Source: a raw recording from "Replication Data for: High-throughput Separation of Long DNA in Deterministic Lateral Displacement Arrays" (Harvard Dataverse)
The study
The authors push stained DNA of several lengths through PDMS micropillar arrays (deterministic lateral displacement, a size-sorting method) and compare its sideways position at the outlet across flow speeds and concentrations.

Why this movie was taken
It is one of many recordings made to measure DNA distribution across the array at different pressures and concentrations. The sample is purified phage lambda DNA (48.5 kbp), 117 µg/mL, the higher of two concentrations; it is inferred from the folder. There are no cells. Grey is widefield fluorescence of DNA stained with a YOYO dye; pillars are unstained. The sample enters along one side beside DNA-free buffer (5x TE, 3% beta-mercaptoethanol, Pluronic). The view is the outlet region, with flow inferred to run bottom to top. Pressure is 200 mbar; speed is not listed. Pitch is about 18 µm, gaps 2.8 µm, row shift 1/50. 10x, 1.6 µm/pixel; 220 frames, 101.7 ms apart, from 18.82 to 41.10 s of a 60 s recording; flow start unknown. The 100 ms exposure blurs moving DNA, and apparent pattern motion can be aliased. Slight smoothing, fixed contrast, gamma 0.7; brightness is not comparable between movies.

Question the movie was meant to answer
How is the DNA distributed across the array width at the outlet under these conditions?

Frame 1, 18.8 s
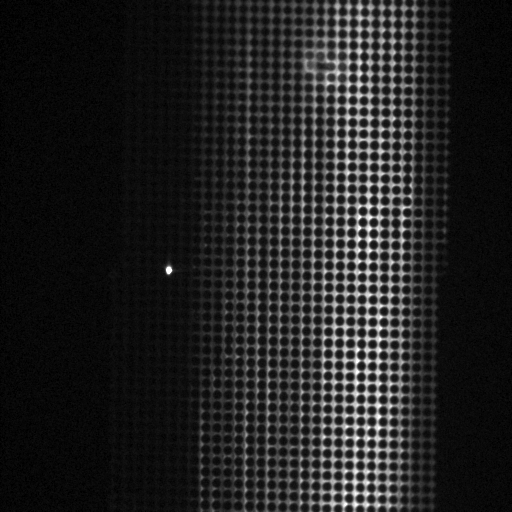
Purified lambda DNA is being driven through a forest of PDMS pillars, which show as dark discs because only the YOYO-stained DNA fluoresces. At rest in dilute buffer, each 48.5 kbp molecule is a flexible coil about 1 to 1.5 µm across. For this gap and row shift, the usual rigid-sphere estimate of the critical size is about 0.6 µm, so an intact coil should be bumped sideways at each row, whereas smaller objects zigzag along with the flow. The pillar columns lean toward the buffer side relative to the side walls, by one column per 50 rows, so bumping would carry DNA toward the buffer. DNA, however, is soft: shear can stretch it and reduce its effective size. In related work 400 µg/mL lambda DNA is about four times the overlap concentration [PMC10893274], so 117 µg/mL is only just above it; the coils may interact and make the solution viscoelastic. The recording asks where the DNA ends up across the outlet under these conditions.

Here DNA already occupies most of the array width, concentrated in a broad band nearer one wall. Its fluorescence falls toward that wall and more gradually across the middle, leaving the opposite lane almost DNA-free, so the sample and buffer streams remain distinct. Uneven streaks along neighbouring pillar columns suggest local differences in DNA concentration, though one exposure cannot show whether they move. The compact bright spot in the DNA-poor lane is probably a stained aggregate, and the hazy patch near the outlet may be a pillar defect or trapped material.

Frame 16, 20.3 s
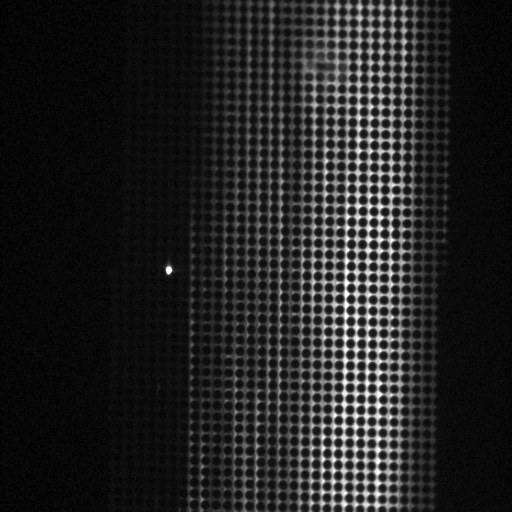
The DNA stream is not a steady ribbon: its border with the buffer shifts by about a column within 1.5 s, while the DNA-rich core stays near the same wall. Late in the interval, DNA fills a further pillar column on the buffer side, first upstream and then progressively toward the outlet. The front can be followed from exposure to exposure, advancing at about 0.6 mm/s, which confirms the inferred flow direction. Nearest the outlet, the same border has instead drawn back slightly. Free diffusion would carry a lambda coil only about a micrometre in this time, so flow must move DNA across an 18 µm column.

The column streaks also rearrange, and the brightest lanes change, so they are mostly passing differences in DNA concentration rather than fixed features. Overlapping, stretched coils could store elastic stress and disturb the flow, but fluctuating sample supply or upstream obstruction could do the same. The bright aggregate stays put, so it is stuck; the hazy patch also stays in place, though its contrast varies.

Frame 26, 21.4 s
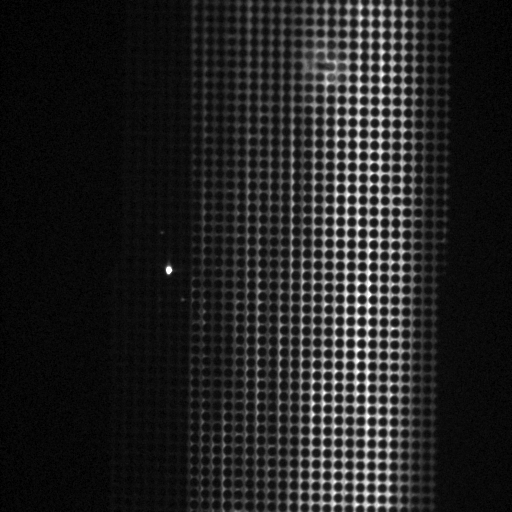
DNA has now reached the outlet end of the buffer-side columns that were still dim there at 20.3 s, making the DNA–buffer border nearly straight along the view. This fits the earlier advance being carried downstream, but the filling was not steady: DNA near the outlet brightened, thinned and returned within about a second. The border therefore still seems to be fed by uneven parcels of DNA. Upstream, the lanes just inside it have become patchily dimmer, while the outermost DNA-filled lane stays in about the same place, so the stream is not simply widening.

The DNA-rich core also varies, with its brightest lanes shifting a column or two toward the near wall in places. Elastic stress among overlapping coils remains possible, but supply fluctuations are not excluded. Beside the stuck aggregate, faint specks come and go in the buffer lane, probably small stray DNA clumps or single molecules, so the lane is DNA-poor rather than empty.

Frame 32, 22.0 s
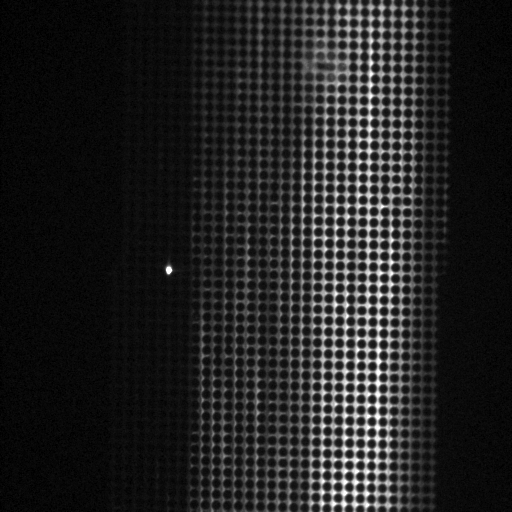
DNA-poor and DNA-rich parcels are being carried along the buffer-side edge in succession. The patchily depleted lanes seen upstream at 21.4 s have largely refilled, while the outermost lanes nearer the outlet have dimmed, so the border there draws back by about a column. A DNA-rich streak in one of these edge lanes appears upstream late in the interval and lies progressively nearer the outlet in successive exposures, at roughly 0.7 mm/s. This supports the inferred flow direction.

The DNA-rich core stays near the same wall but is rearranging: upstream of mid-view its brightest lane lies about one column closer to that wall, and near the outlet one narrow lane now stands out. Lanes gain and lose DNA without the whole stream shifting, so local concentration seems to vary within a fairly stable distribution. Elastic interactions among overlapping coils or an uneven supply could both cause this. The stuck aggregate has not moved. Just upstream of it, one speck slowed, slid sideways between pillars and joined the next column toward the DNA stream, as expected of an object that zigzags instead of being bumped, although the side wall also steps inward near there and may deflect it.

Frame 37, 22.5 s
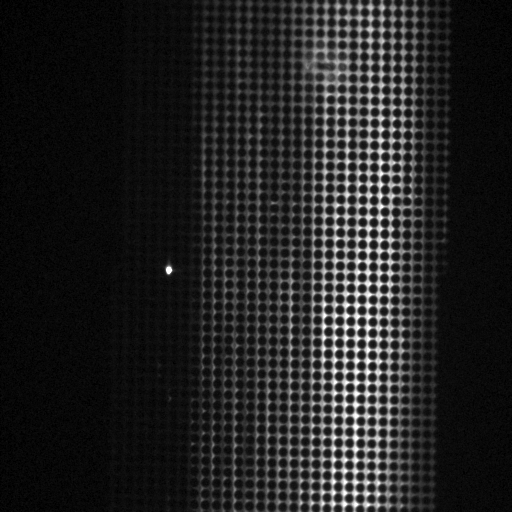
The DNA-rich core is being trimmed on its buffer-facing side, probably because a less concentrated stretch of solution is arriving from upstream. The flanking lanes thin by a column or two, first in the upstream part of the view and then progressively nearer the outlet, while the core's centre stays bright. This order supports the inferred flow direction, and patterns in the core advance at about 0.55 mm/s. The narrow lane that stood out near the outlet has blended into its neighbours, so it was a passing streak of DNA rather than a preferred path.

At the outer border, the DNA-rich streak that was entering at 22.0 s now lies past mid-view, brightening the edge nearer the outlet; the lane behind it is thinner and the faintest outer lane has emptied around mid-view. Core flank and outer edge therefore vary somewhat separately, which points to local lane-by-lane differences rather than a sideways shift of the whole stream. Elastic interactions could produce this, but uneven supply remains possible. Faint specks have returned to the buffer lane, upstream of the stuck aggregate, suggesting that stray DNA still enters it intermittently.

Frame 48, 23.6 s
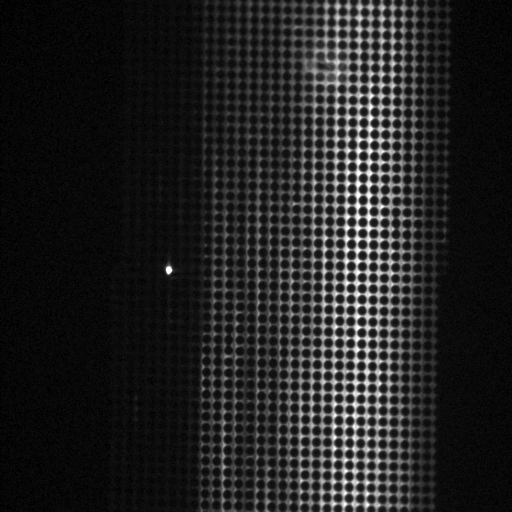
The DNA-rich core is narrowing to a few lanes while its centre stays in place. Around mid-view it has lost DNA on both sides, so the thinning is no longer confined to the buffer-facing flank. The DNA-poor strip that bordered that flank has partly filled, replacing a sharp step with a gradual decline in concentration. Either DNA is spreading sideways from the core, or solution with a different cross-stream profile is arriving from upstream; these frames cannot separate the two. Sideways spreading would need flow disturbance, since diffusion is too slow.

The outer border has drawn back by about a column along much of the view, so losses that were local at 22.5 s now extend further. With the core's centre unmoved, this still argues against a sideways shift of the whole stream. Elastic disturbances among overlapping coils and uneven supply both remain possible. In the buffer lane, stray DNA comes up the stuck aggregate's own column, slows as it nears it and reappears one column closer to the DNA stream. Either the aggregate diverts it, or it is zigzagging with the flow.

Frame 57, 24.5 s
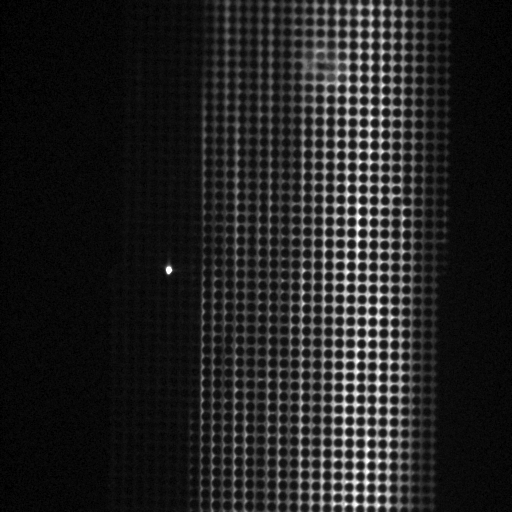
The sharp step between the DNA-rich core and the thinner middle lanes is returning, probably because solution with a different cross-stream profile is arriving from upstream. A DNA-poor strip reappears beside the core in the upstream half, then lies progressively nearer the outlet, while the core behind it widens again to several lanes. This order favours transported profiles over DNA spreading sideways in place, the question left open at 23.6 s, although the profile itself could have been shaped by disturbances farther upstream.

In the dilute middle lanes, a few narrow DNA-rich streaks shift toward the outlet in the same way and now reach its end, with depleted lanes between them. The outer border has refilled along much of the view, and the most upstream part has gained faint DNA in one further column. The distribution therefore keeps fluctuating around a similar average position. Elastic disturbance and uneven supply remain possible causes. The buffer lane's short streak has gone, while the stuck aggregate stays.

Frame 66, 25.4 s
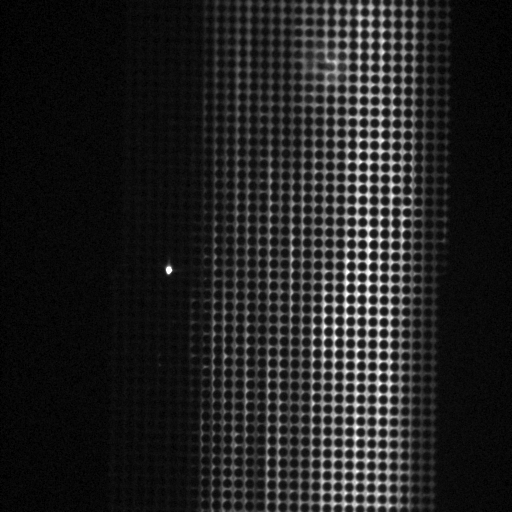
Another change in the DNA profile is travelling toward the outlet. The core gains DNA-rich lanes on its buffer-facing side, first at the upstream end of the view and then up to about mid-view, while nearer the outlet it stays narrower and the DNA-poor strip beside it fills, softening the step again. Core widening and narrowing therefore now sit side by side along the flow, as expected if differently shaped stretches of solution follow one another; this supports the transport reading at 24.5 s.

The outer border behaves separately: its outermost bright lane thins from upstream to about mid-view, while the faint DNA one column farther out now lies nearer the outlet. Edge loss alongside core gain argues against a simple change in total DNA supply, though uneven delivery across the inlet could still do it. Elsewhere, concentrated long DNA in pillar arrays has formed elastic flow patterns, so overlapping coils are a plausible source, but these frames do not show where the patterns begin.

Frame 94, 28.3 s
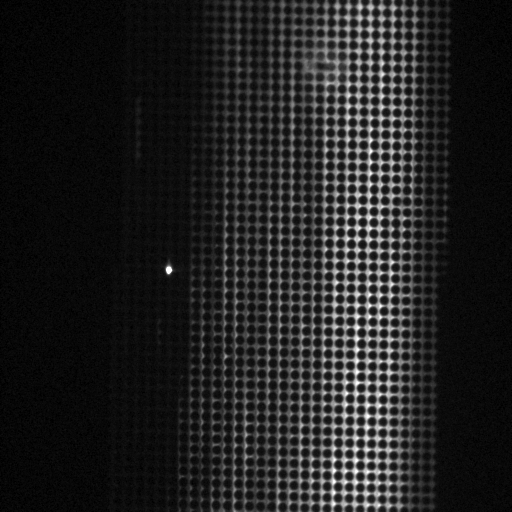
The DNA stream is pushing into the buffer along its outer border. Dilute DNA first fills an extra lane at the upstream end, then lines that lane to just past mid-view while one more lane fills upstream. Nearer the outlet the border has not followed and the edge lanes are dimmer, so the advance looks like another profile carried in by the flow.

The core has narrowed, widened and sharpened again. Now it still ends in a fairly sharp step past mid-view, while its upstream part has faded into a gentler slope. Edge gain and core softening could reflect sideways redistribution of DNA farther upstream, perhaps by elastic flow among overlapping coils, or simply two separate parcels or uneven delivery.

A streak in the otherwise DNA-poor lane appears upstream, then in the same column near the outlet half a second later. If it is one clump, it travels about 0.9 mm/s, and its blur length roughly agrees. Buffer would then cross the view in about a second; DNA-rich lanes may differ.

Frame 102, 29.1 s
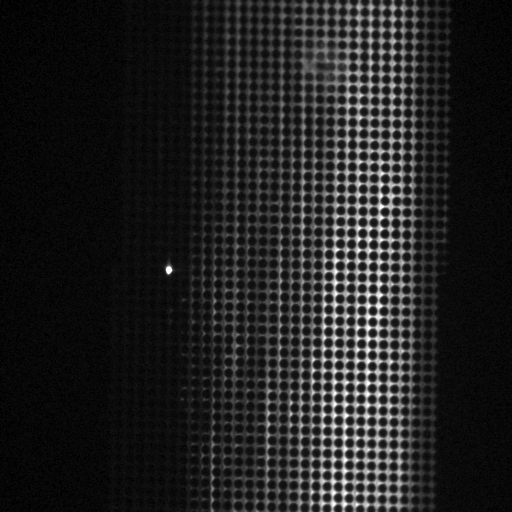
The DNA parcel that was advancing into the buffer has reached the outlet. Edge lanes that were dim there at 28.3 s now carry dilute DNA, while the outermost upstream lane has nearly emptied and that part of the border has drawn back about a column. The advance was therefore a passing parcel, not lasting widening of the stream. Much of the DNA in that outermost lane never travelled its full length: small streaks slow, slide between pillars and merge with the next column toward the DNA stream. Such DNA is zigzagging with the flow rather than being bumped, so it behaves as smaller than an intact coil, perhaps because it is stretched.

The core is also changing. Upstream, it has gained DNA-rich lanes on its buffer-facing side, beside newly depleted middle lanes crossed by narrow bright streaks; nearer the outlet it is narrower and fainter. The sharp step seen at 24.5 s has thus returned upstream. Elastic flow among overlapping coils or uneven delivery could do this.

The clump's streak moved on by about its own blur length per exposure and left the view at the outlet, supporting a buffer speed near 1 mm/s.

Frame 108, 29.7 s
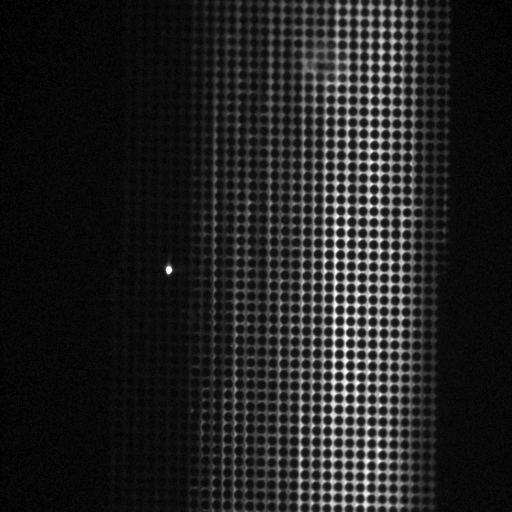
The sharp-stepped DNA profile that had entered upstream at 29.1 s is being carried toward the outlet. The core's gain of DNA-rich lanes on its buffer-facing side, then clearest from mid-view upstream, now reaches most of the way downstream. Narrow DNA streaks in the dilute lanes move the same way, staying in their columns as both front and tail advance. This looks like transport rather than DNA spreading in place. Because the columns lean toward the buffer side, DNA that keeps its column is being carried sideways, as in bumped motion.

Patterns in the dilute lanes advance at about 0.7 mm/s and those in the core at about 0.5 mm/s, both slower than the buffer-lane clump. They can be followed through many exposures, so this ranking is not an aliasing effect. Viscous, overlapping coils could slow DNA-bearing lanes, but different lane resistance could also explain the gap.

Upstream, the core's flank has broadened again by a column or so and new streaks have entered. Near the outlet the outermost lanes have thinned. The source, elastic flow or uneven delivery, still lies out of view.

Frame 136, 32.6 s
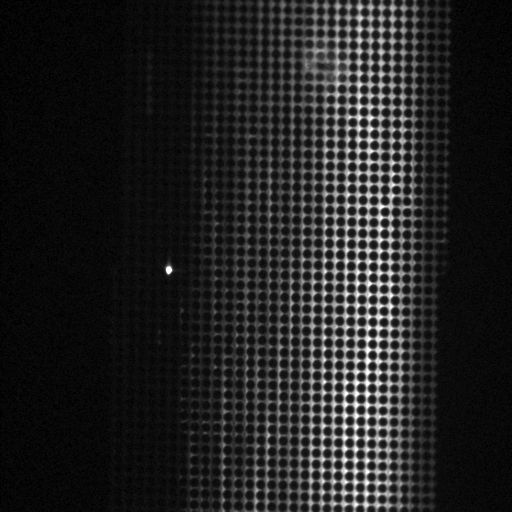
The sharp-stepped DNA profile has passed, and a smoother one has followed it. About midway through the interval the core was broad with an abrupt buffer-facing edge along most of the view. That flank then softened from upstream, leaving a gradual slope and brightest lanes two or so columns nearer the wall around mid-view. This order again fits carried-in profiles.

At its broadest, the core coexisted with a bright outermost DNA lane, first upstream and half a second later extending most of the way to the outlet. Core gain therefore does not require edge loss, so there is no simple trade of DNA between core and edge, and uneven supply remains as plausible as elastic flow. That edge lane has since thinned, while faint DNA and specks reach about a column farther out upstream.

A streak in the buffer lane moved roughly 0.5 mm toward the outlet along one column in about half a second. If it is one clump, this and its blur length independently support a buffer speed near 0.9–1 mm/s.

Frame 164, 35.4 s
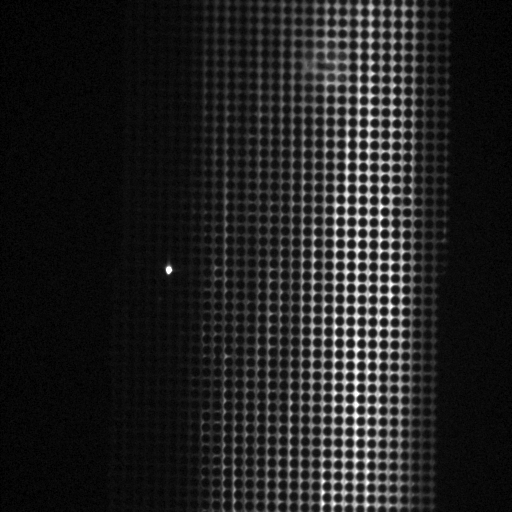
The DNA distribution keeps fluctuating about much the same average rather than settling. The core first drew in to fewer lanes, then at about 34.0 s sloped gradually toward the buffer. It narrowed and brightened again upstream, and has since broadened into a DNA-rich block with a fairly sharp step around mid-view. Its brightest lanes upstream now lie a column or two farther from the near wall, while those near the outlet have barely moved, so this is not a rigid sideways shift.

The faint DNA that reached into the buffer upstream at 32.6 s has gone, drawing the border back by one or two columns, while an edge lane near the outlet has filled. A narrow streak in the dilute lanes also lies farther downstream than before. Both fit passing parcels, but do not separate elastic flow from uneven supply.

A small bright spot sits on one pillar in the dilute lanes while its surroundings change. The same pillar has shown it on and off since about 21.7 s, so this is a recurring site where DNA is trapped, perhaps a rough or damaged pillar, rather than one clump that has just snagged.

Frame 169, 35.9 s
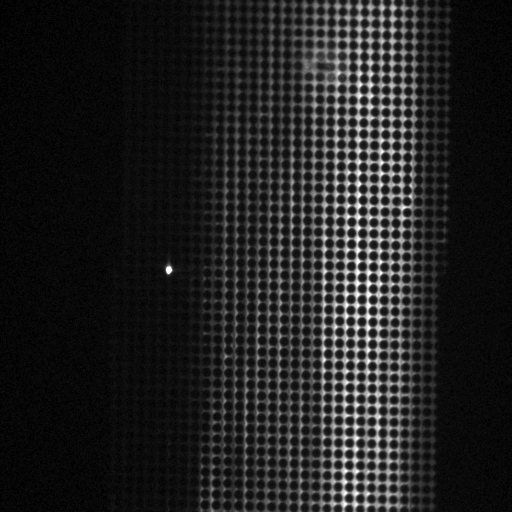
A steeper-sided DNA profile is being carried toward the outlet behind the broad DNA-rich block seen at 35.4 s. The core's buffer-facing flank loses about two DNA-rich lanes, first upstream and then progressively up to around mid-view, leaving a sharp step where concentration had tapered. Nearer the outlet, the core has instead gained bright lanes, as expected if the broad block has moved on. The core's centre has stayed within about a column, so this is trimming of one flank rather than a sideways shift.

The outer border also changes: the edge lane that had filled near the outlet has emptied again, drawing the border back by a column or two, while dilute DNA refills the outermost lane at the upstream end. Both fit passing parcels, probably shaped upstream by elastic flow of overlapping coils or by uneven supply, which remain unresolved. The bright spot in the dilute lanes stays on its pillar while these changes pass, supporting a snagged clump.

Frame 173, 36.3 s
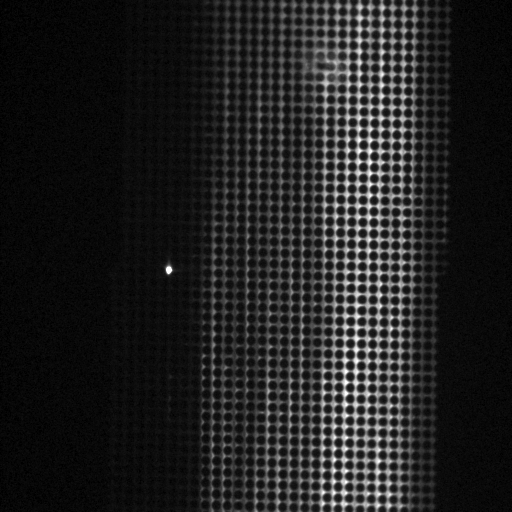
The steep-sided DNA profile is moving on toward the outlet, and a more graded one follows it. The sharp buffer-facing step, previously clearest from mid-view upstream, now extends downstream of mid-view. Behind it, at the upstream end, the lanes beside the core have gained DNA, so concentration falls off gradually around a core whose brightest lanes remain within about a column of where they were.

Dilute DNA is also advancing along the outer border: the lane just inside it fills progressively downstream, roughly 0.3 mm in 0.4 s. Streaks in the middle lanes advance about four to five pillar rows per exposure in their own columns. Both correspond to about 0.75–0.8 mm/s, against about 0.5 mm/s for patterns in the core, so the core's solution moves more slowly than the dilute lanes.

The bright spot on its pillar in the dilute lanes is less conspicuous but still there, partly hidden by the DNA passing it. Elastic flow and uneven supply remain unresolved.

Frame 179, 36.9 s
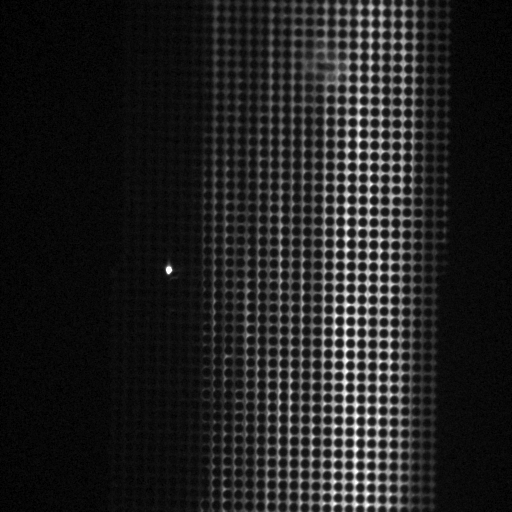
The flow is carrying a DNA-rich edge parcel out toward the outlet, with more dilute solution behind it. The outer lanes that filled upstream at 36.3 s now carry DNA farther downstream, and the lane just inside the border reaches the outlet end. At the upstream end the outermost lanes have thinned, drawing the border back by about a column or less. This again looks like a passing parcel, not lasting spread into the buffer.

The core changes separately. Its steep step now lies at and beyond mid-view, while upstream the flank stays gently graded and slightly fuller, although the brightest single lane there has moved about one column toward the near wall. Upstream, then, the edge thins without matching loss from the core, so a uniformly weaker supply would not explain it; elastic flow or laterally uneven delivery still could.

The small bright spot on its pillar in the dilute upstream lanes is clear again, so it was masked by passing DNA rather than released. The buffer-lane aggregate stays stuck.

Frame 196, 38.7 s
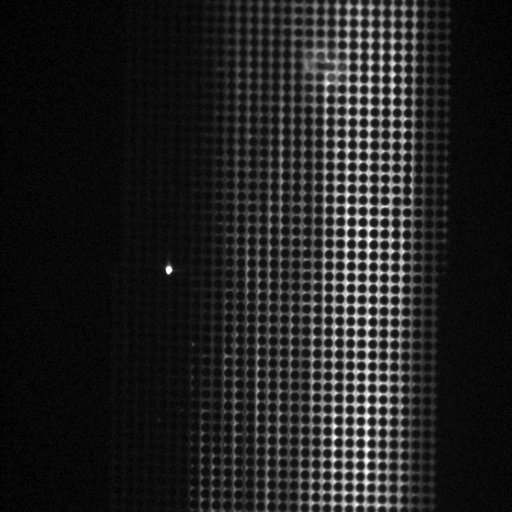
A broad, sharp-sided DNA core has been carried through the view, with a more graded profile now following it. From about 37.5 s, the core gains DNA-rich lanes on its buffer-facing flank. By 38.0 s it ends in an abrupt step around mid-view, and that step now reaches close to the outlet. At the upstream end, the flank has meanwhile softened into a slope, while the core's centre has moved by less than a column.

The outer border thinned from upstream to outlet as the broad core passed, and it is still drawn back by about a column from mid-view to the outlet. Upstream, dilute DNA has refilled one or two columns since about 38.4 s, beside the softer core. This resembles the pairing at 28.3 s, but over the recording so far edge and flank have varied almost independently, so it is weak evidence for redistribution between them. Elastic flow and uneven supply both remain plausible. Stray specks in the buffer lane near the advancing border are probably DNA, and the aggregate remains stuck.

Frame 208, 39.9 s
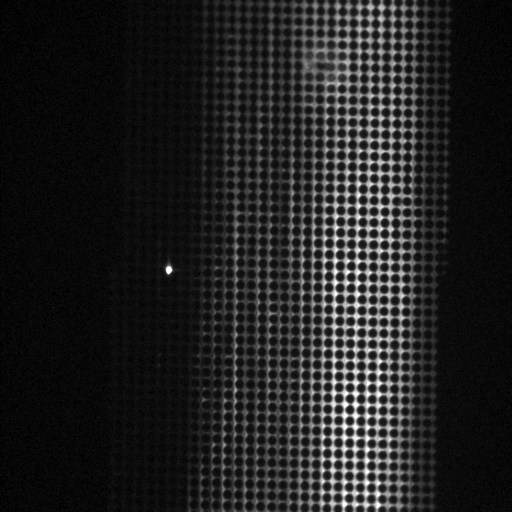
The softer, more graded DNA profile that was entering at 38.7 s has been carried to the outlet, and a new steep-sided core is following it. Near the outlet, the core's buffer-facing step has given way to a gentle slope. Upstream, DNA-rich lanes have brightened behind an abrupt step since about 39.5 s, and this step now reaches past mid-view beside thinned middle lanes. The core's brightest lanes stay within a column or two, so profiles are again being replaced without a sideways shift of the whole stream.

Dilute DNA along the outer border has moved downstream too, filling about one further column from mid-view onward and reaching the outlet only briefly, at about 39.7 s. In the outermost column that filled upstream, streaks slow and slip into the next column toward the DNA stream before they reach mid-view. This sideways step fits zigzag motion, and it keeps the border from advancing as far into the buffer at the outlet as it does upstream. Neither this nor the core's new profile reveals whether elastic flow or uneven supply shaped the parcels. The buffer-lane aggregate remains stuck.

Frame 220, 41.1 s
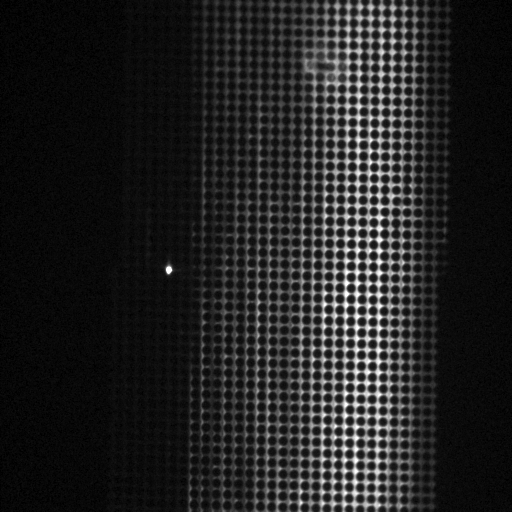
The DNA-rich core is again becoming more graded as its steep-sided profile is carried out. The abrupt step moved past mid-view by about 40.3 s; since about 40.7 s its flank has softened upstream, with dilute lanes gaining DNA. The narrow streak in those lanes has moved downstream and largely left, giving a more even spread. Dilute DNA has also filled the outer border progressively toward the outlet, while another edge parcel enters upstream after a brief thinning there. A fuller edge beside a softer core recurs here, but the two have not been consistently paired, so this does not favour exchange between them over uneven supply.

Over the 22 s shown, DNA stays most concentrated near one wall, with a dilute shoulder across the middle and a DNA-poor buffer lane. Core flank and border fluctuate by a few columns around a core whose centre holds within half a column or so, without lasting drift, so the outlet distribution needs averaging over many passing parcels. Elastic flow of overlapping lambda coils remains possible but unproven, since its origin lies out of view.

